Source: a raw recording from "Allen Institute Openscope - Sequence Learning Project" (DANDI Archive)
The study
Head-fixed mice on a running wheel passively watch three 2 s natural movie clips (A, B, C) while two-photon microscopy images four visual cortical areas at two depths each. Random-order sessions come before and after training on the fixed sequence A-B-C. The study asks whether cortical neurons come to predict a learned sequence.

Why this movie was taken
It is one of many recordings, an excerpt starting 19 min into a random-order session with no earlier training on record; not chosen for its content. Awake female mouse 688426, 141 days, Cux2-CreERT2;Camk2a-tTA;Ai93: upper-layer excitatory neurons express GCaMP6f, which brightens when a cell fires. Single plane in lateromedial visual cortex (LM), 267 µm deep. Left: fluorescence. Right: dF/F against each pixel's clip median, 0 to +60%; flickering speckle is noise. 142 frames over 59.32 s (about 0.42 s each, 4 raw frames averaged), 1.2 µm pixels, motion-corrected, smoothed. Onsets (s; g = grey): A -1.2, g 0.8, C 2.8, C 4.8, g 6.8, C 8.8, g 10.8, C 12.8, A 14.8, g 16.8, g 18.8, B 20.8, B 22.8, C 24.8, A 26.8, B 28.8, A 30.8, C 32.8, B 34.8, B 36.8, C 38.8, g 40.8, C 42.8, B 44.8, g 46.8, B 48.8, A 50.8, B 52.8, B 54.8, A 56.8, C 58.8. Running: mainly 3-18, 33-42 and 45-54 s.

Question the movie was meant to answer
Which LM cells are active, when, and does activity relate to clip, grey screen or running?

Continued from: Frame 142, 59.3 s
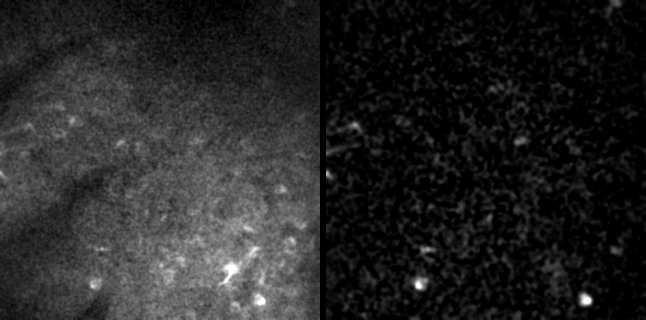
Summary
LM receives visual input largely through V1, and GCaMP6f reports its upper-layer excitatory neurons' spiking as calcium rises. Across this minute the patch worked sparsely: a few neurons were strongly active, then others took over. One soma began bright and faded over about 6 s; it probably fired again at 22.3 (weakly), 45.0 and 58.9 s. Brief bursts followed near the vessel shadows and cluster (7.6-15.6 s), with five somata joining within one frame at 10.1 s and six at the B-to-C switch at 24.8 s. Two clustered neurons then alternated: the outer at 24.8-25.7 s, the stalked one at 27.4-27.8 s, the outer again at 28.2-29.9 s. During B, a burst cell and a far-edge cell peaked at 36.2-36.6 s, but faded through the repeat. A vessel-side soma and the stalked neuron fired at 39.1 s, followed by near-silence in grey and early C (41.2-43.3 s). Small groups appeared in B at 46.3 and 49.2 s, a lower-edge cell was active in A (51.3-53.4 s), and others turned over during B at 53-56 s. Two somata remained active at the end. The steady tissue changed only slowly with running, so axial movement explains few of the abrupt onsets, though brief shifts cannot be excluded.

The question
The movie answers partly. It shows which cells are active and when, but does not establish what drives them. New bursts were about half as frequent in grey as in clips (roughly 0.6 versus 1.1 per frame), and within clips equally frequent with and without running. The grey difference is weak: it rests on seven grey periods and was absent in recordings from another mouse's LM and from this mouse's shallower LM. No cell followed one clip reliably. Two leads remain. The burst cell rose about 1.4-1.9 s into B at 36.2 and 54.3-54.7 s, each time the first B of a pair, but not in five other Bs or afresh in the repeats. Thin neurites at the tissue edge lit up within 1 s of C onset in three of nine Cs (3, 13 and 59 s) and at no other time. The lower-edge cells of the last two As are different neurons about 30 µm apart, so they give no A response. The stalked neuron fired in C, A and B. In V1, movie responses are sparse, well timed but stochastic (PMC8397750), so failed repeats do not rule out tuning. Many more repeats are needed.

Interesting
1. Some neurons held calcium for seconds (0-6, 36.2-38.7 and 51.3-53.4 s), while others lost it within a second. The first cell's signal halved in about 2 s, too slow for GCaMP6f after a single brief burst; continued firing or slow clearance could explain it. The plateau at 51.3-53.4 s suggests continued firing. Moderate confidence. Simultaneous cell-attached recording and imaging would separate these.

2. The branching neuron in the cluster stayed bright with little dF/F, and it looks alike in a recording of the same tissue five days later, which argues against rapid degeneration. It could carry much indicator, have high resting calcium, or be unhealthy. The persistent brightness is clear; its cause is a guess. Test with lifetime calcium imaging, histology for nuclear GCaMP and repeated imaging over weeks.

3. The edge neurites lit up in three Cs without a matching change in the steady tissue beside them, and with running starting, slowing or absent. They could be dendrites or axons of a C-responsive cell outside the plane. Low to moderate confidence, because six Cs failed and they were picked out afterwards. Volumetric imaging over many C repeats, with eye tracking, would find the parent cell and test reliability.

